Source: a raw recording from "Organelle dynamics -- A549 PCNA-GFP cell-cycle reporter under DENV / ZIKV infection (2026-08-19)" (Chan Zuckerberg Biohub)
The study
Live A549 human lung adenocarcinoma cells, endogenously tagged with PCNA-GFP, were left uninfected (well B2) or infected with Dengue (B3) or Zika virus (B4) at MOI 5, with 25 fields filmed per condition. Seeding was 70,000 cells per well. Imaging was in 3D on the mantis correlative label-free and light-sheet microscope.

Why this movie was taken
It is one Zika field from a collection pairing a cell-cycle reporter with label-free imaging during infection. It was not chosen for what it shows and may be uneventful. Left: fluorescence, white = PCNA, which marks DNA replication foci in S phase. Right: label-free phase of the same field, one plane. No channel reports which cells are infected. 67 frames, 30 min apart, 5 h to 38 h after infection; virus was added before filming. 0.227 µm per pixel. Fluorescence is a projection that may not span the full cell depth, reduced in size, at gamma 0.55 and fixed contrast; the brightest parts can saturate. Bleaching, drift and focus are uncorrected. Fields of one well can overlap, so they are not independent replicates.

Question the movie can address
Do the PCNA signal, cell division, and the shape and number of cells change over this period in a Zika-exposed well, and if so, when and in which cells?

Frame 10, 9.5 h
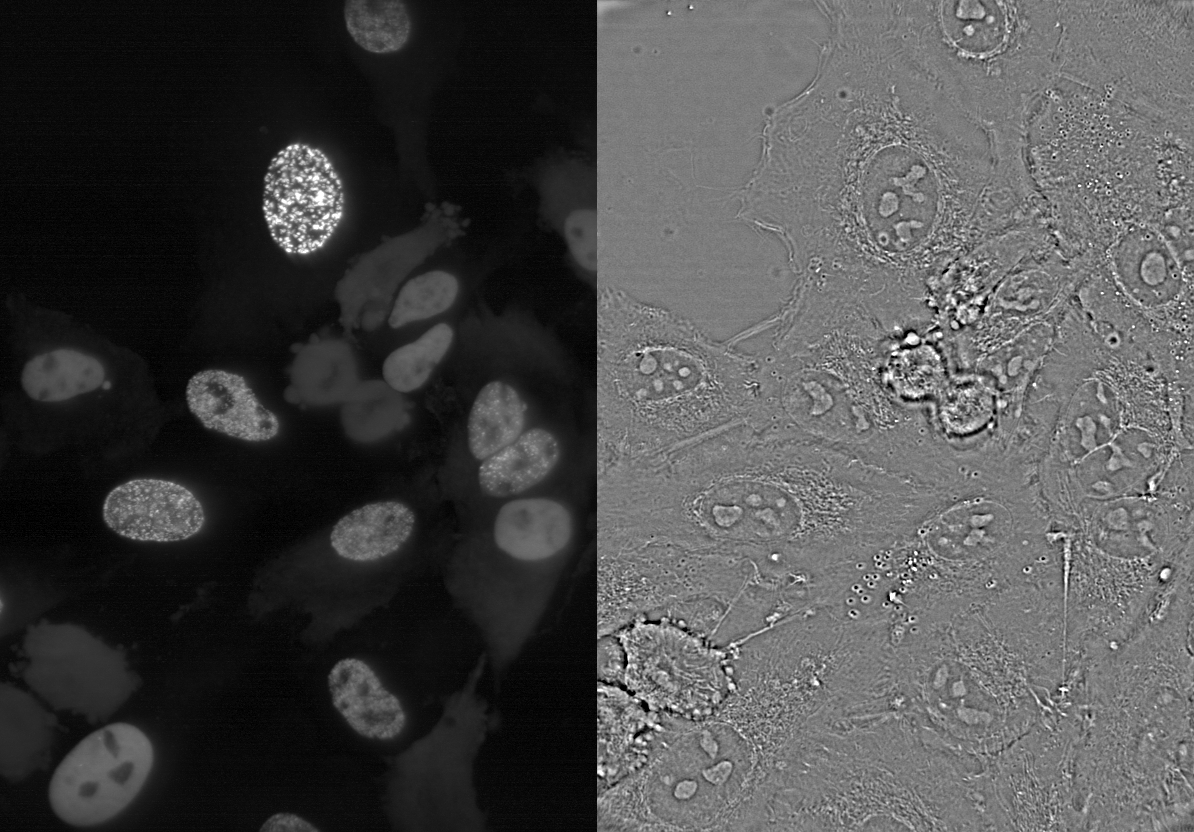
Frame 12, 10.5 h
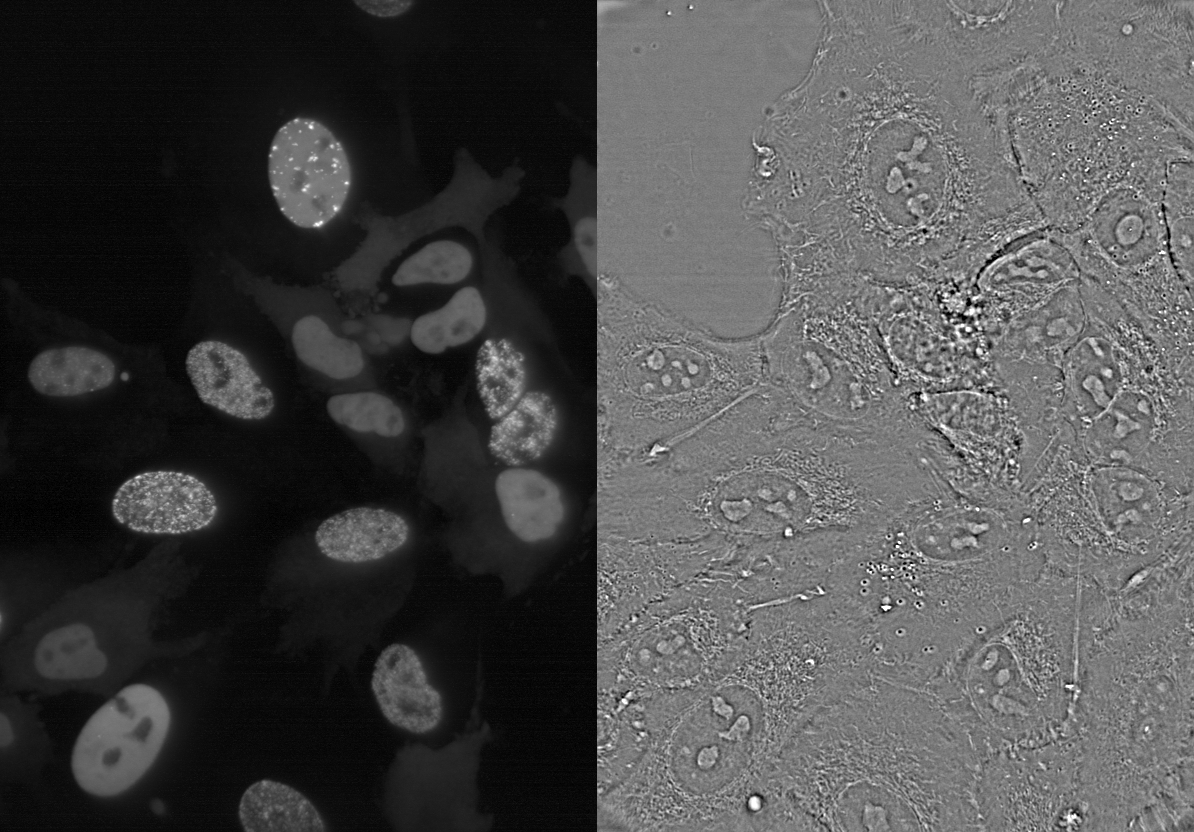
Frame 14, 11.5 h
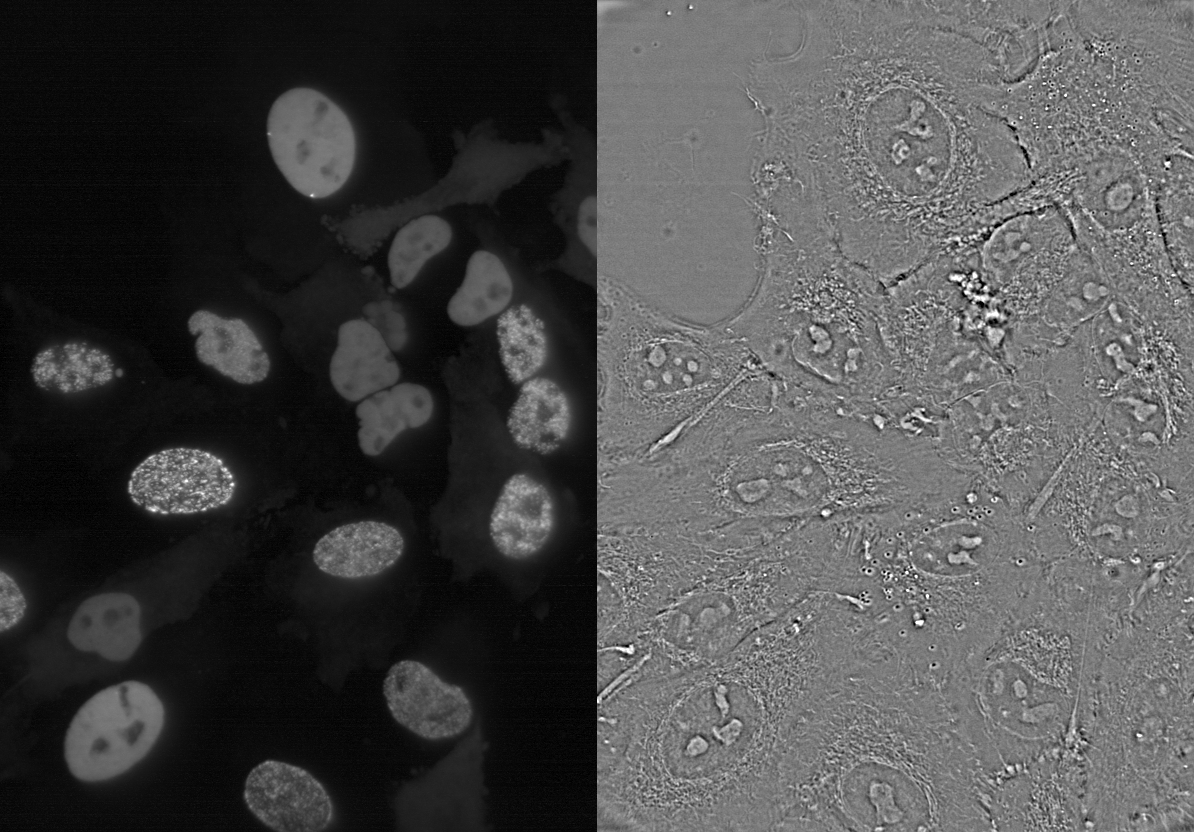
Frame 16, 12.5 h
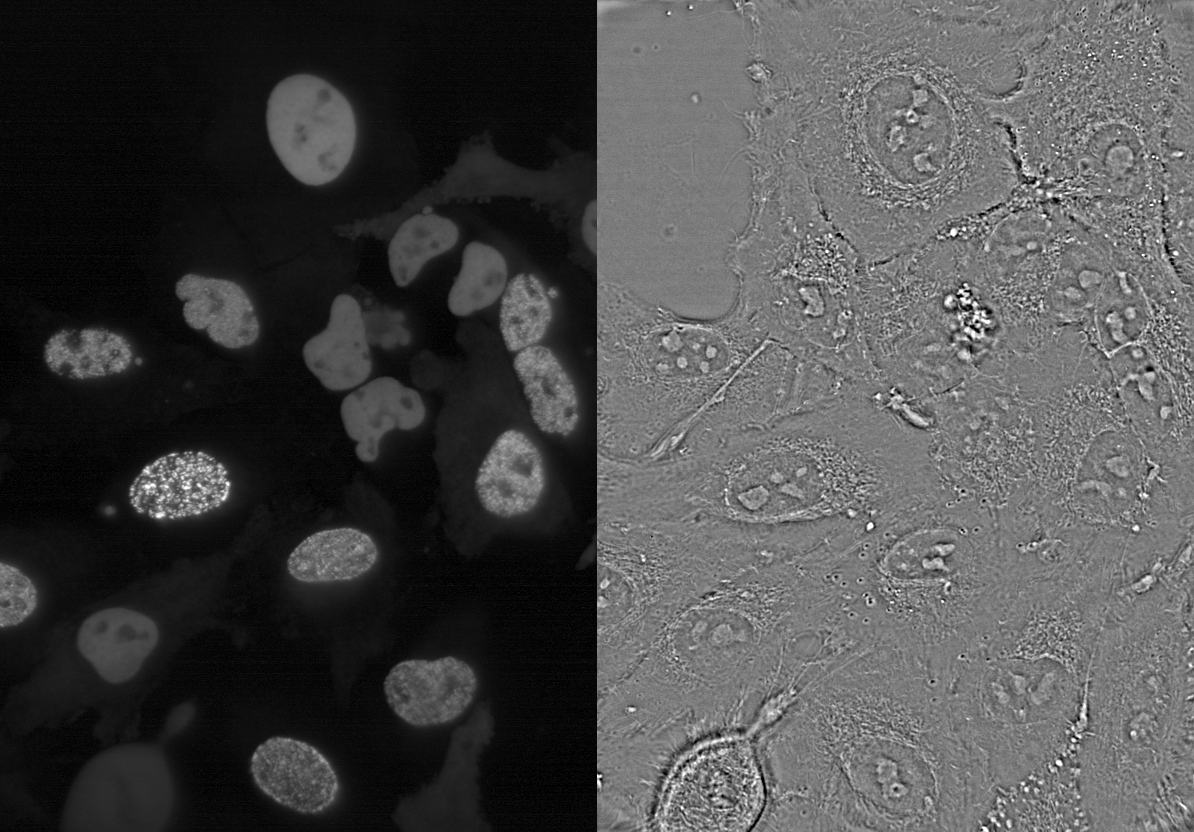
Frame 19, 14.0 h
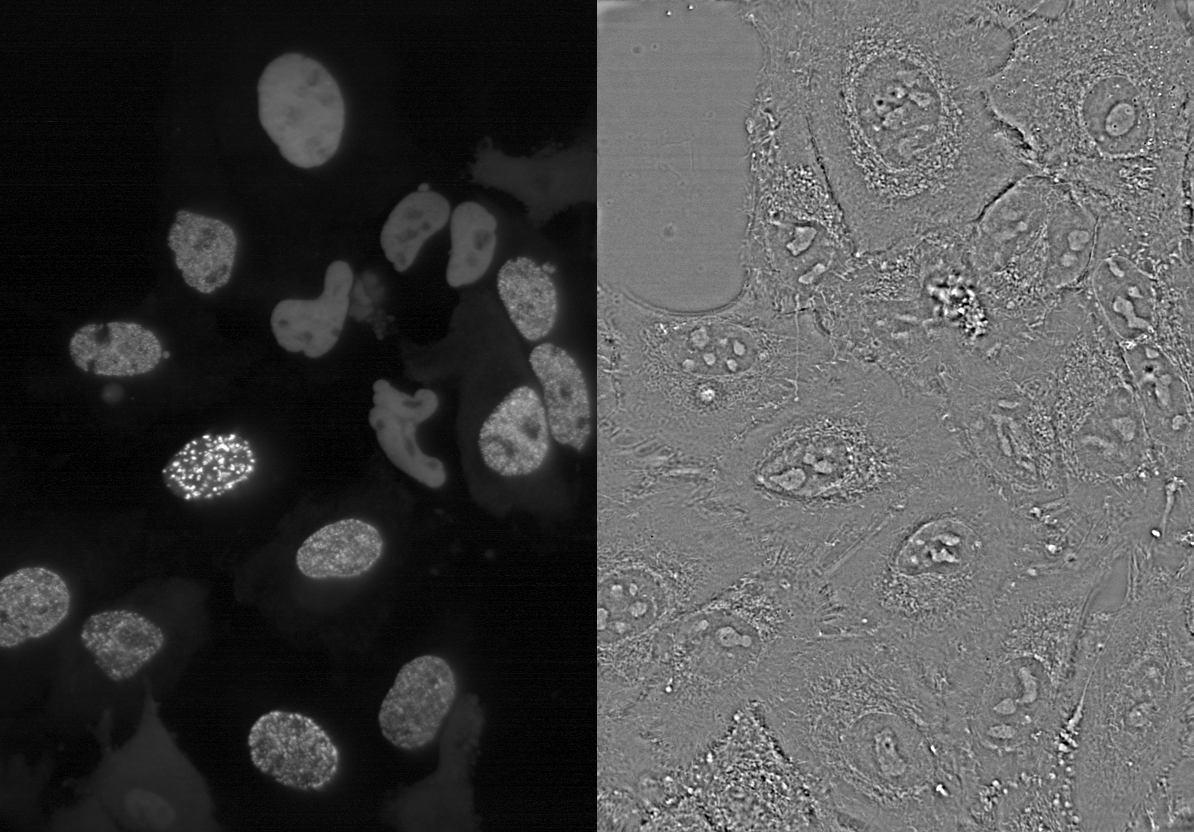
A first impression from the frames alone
Many dying cells are daughters born during the movie, and late-born ones die soonest. Seen, by following positions: one former-partner daughter (born 9.5 h) dies at about 22.5 h. The top daughters (born 15 h) collapse at about 23.5 and 26-27 h. The right central daughter (born 19 h) appears to be the cell that blebs at 25.5 h, and its left sister appears to be the neighbour that contracts by 27 h. Birth-to-collapse time would shrink from about 13 h to 6-8 h. Both members of late pairs fail within hours of each other, while older nuclei such as the focal pair persist. Inference: recent mitosis may sensitise exposed cells, or sisters may share an inherited viral or damage load. Deaths of older cells at 18.5, 24 and 35 h show birth is not required.

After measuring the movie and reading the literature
Later-born daughter cells not shown to die sooner
In four Zika-exposed fields 23 of 39 followed daughter cells died, but once 20 hours had passed since exposure later-born daughters died at about the same rate as earlier-born ones, so the shorter lives of late-born cells mostly reflect having been born closer to the time when cells were dying.

The first reader saw real events. All five named daughter deaths hold up when each nucleus is followed: the partner daughter born at 9.5 h dies at 22.5 h, the top daughters born at 15 h at 23.5 and 26.0 h, and the central daughters born near 19 h at 25.5 and 26.5 h. The partner's lobed sister also dies, at about 29.5 h, 20 h after birth.

The rule drawn from them is not supported. In those pairs lifetime falls one hour per hour of later birth, but death time is unrelated to birth time, and shuffling death times gives the same slope (-1.01 observed, -1.00 shuffled). If cells begin to die at a given time since exposure, late birth must shorten the interval. Of 25 late-born daughters in four Zika fields, 14 died and 11 did not. In field 0136 all four born at 19-20 h lived to 38 h, while two born near 8.5 h died. After 20 h, late-born daughters died at 0.047 per hour and early-born at 0.053; comparing ages under and over 13 h at matched times gives a ratio of 1.11, p=0.79.

Several measurements go against my reading. Cells not born during filming died in the Zika fields as early as 9, 12.5, 13, 16.5 and 18.5 h, so there is no sharp lethal window for all cells; two of these, in 0099, may be sisters born before filming. In the main movie young cells died 2.24 times as often (p=0.24), with a peak at 9-13 h of age, and the other fields point the opposite way (0.31, p=0.15). In the main movie later-born cells also died later (slope +0.61), partly forced because death follows birth. A two-fold effect of recent mitosis is not excluded.

Daughter death was seen in all three further Zika fields and in neither of two uninfected ones, but these are single wells with no infection marker, so the cause is untested. Sisters died 0.5-7 h apart, somewhat closer than shuffled daughters but not significantly, and neighbourhood was not separated from inheritance: in 0136 an unrelated neighbour died closer to one daughter than her sister did.

I put 0.7 on lead time and example choice as the source of the trend. Progeny death after division is already published for Zika in neural progenitors (PMC5180086). The record has no paper; its archived lineage graph over all fields is the test that remains.

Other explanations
1. Recent mitosis sensitises exposed cells. For: main ratio 2.24 and the 9-13 h age peak; a 33 h division with a round phase of about 2 h ended in death about 4 h later; published progeny death. Against: ratio 0.31 elsewhere, pooled 1.11; 1 death in 194.5 cell-h under age 5 h (confounded with time after exposure); 3 of 4 main units not seen to divide died. Probability 0.15. Decisive test (infection marker, all 25 fields, blinded lineages) cannot be run here.

2. Sisters share an inherited load. For: gaps smaller than shuffled in 7 double-death pairs, not significant in either set (P=0.07-0.24). Early pair counts had 6 both-dead, 5 both-alive, 3 mixed of 14. Against: sisters are neighbours; in 0136 an unrelated adjacent cell died at 27.0 h, nearer to one daughter (27.5 h) than its own sister (29.5 h). A neighbour-matched test was not run. Probability that a real sister correlation exists 0.3.

3. Local clustering or bystander death: possible, untested.

4. Well effect or light damage: controls filmed the same way had no deaths; one well per condition leaves a well effect open.

5. Tracking swaps: rejected for the five named cells; possible for edge cells and for the pair born 22 h in main, which is crowded late.

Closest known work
Nearest: PMC5180086 (Souza 2016, passages opened). Live imaging of Zika-infected human neural progenitors, at least 500 mitoses per condition; reports 'death of progeny after cell division', including bipolar division followed by death in interphase. Same: daughters of Zika-exposed dividing cells die. Differs: cell type, 24-72 h; the passages read have no birth-time or sister-timing test. Left as new here: only that the same is seen in A549 in one well, and that an apparent birth-time effect is not supported.

PMC9093132 (Rychlowska 2022, passages opened): Zika-driven mitotic catastrophe in neural progenitors, milder in U-2 OS.

PMC7349056 (Schilling 2020, passages opened): at low dose wild-type A549 were protected, RIG-I knockouts died with blebbing over days; differs in dose and time.

PMC6039982 (Korsnes 2018, passages opened): A549 pedigrees under a marine toxin; sisters tend to die by the same mode; no virus.

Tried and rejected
- Swapped central identities: rejected.
- Deaths within 14 h of birth: main early 2/5 against late 8/11, p=0.30; pooled 2/14 against 8/19, p=0.13, before four daughters were added. Leans towards the first reader, but does not correct for time since exposure.
- Age effect stratified by time since exposure: main 2.24 (p=0.24), others 0.31 (p=0.15), pooled 1.11 (p=0.79).
- Sister-gap shuffles: not significant.
- Imaging: no duplicate frames or jumps, negligible saturation. The projection and single phase plane could hide floating or out-of-focus cells and shift a death by a frame or more, and could make a nucleus look absent; they could not create the blebbing seen in both channels for the named deaths. The fixed excerpt (5-38 h) does bias lifetimes: late births cannot show long ones.
- Not run: neighbour-matched sister test, blinded or automated lineages, dengue, infection status.
- The pair of nuclei born 8.5 h in main, apparently in one cell beside an anucleate body, was counted as one unit.

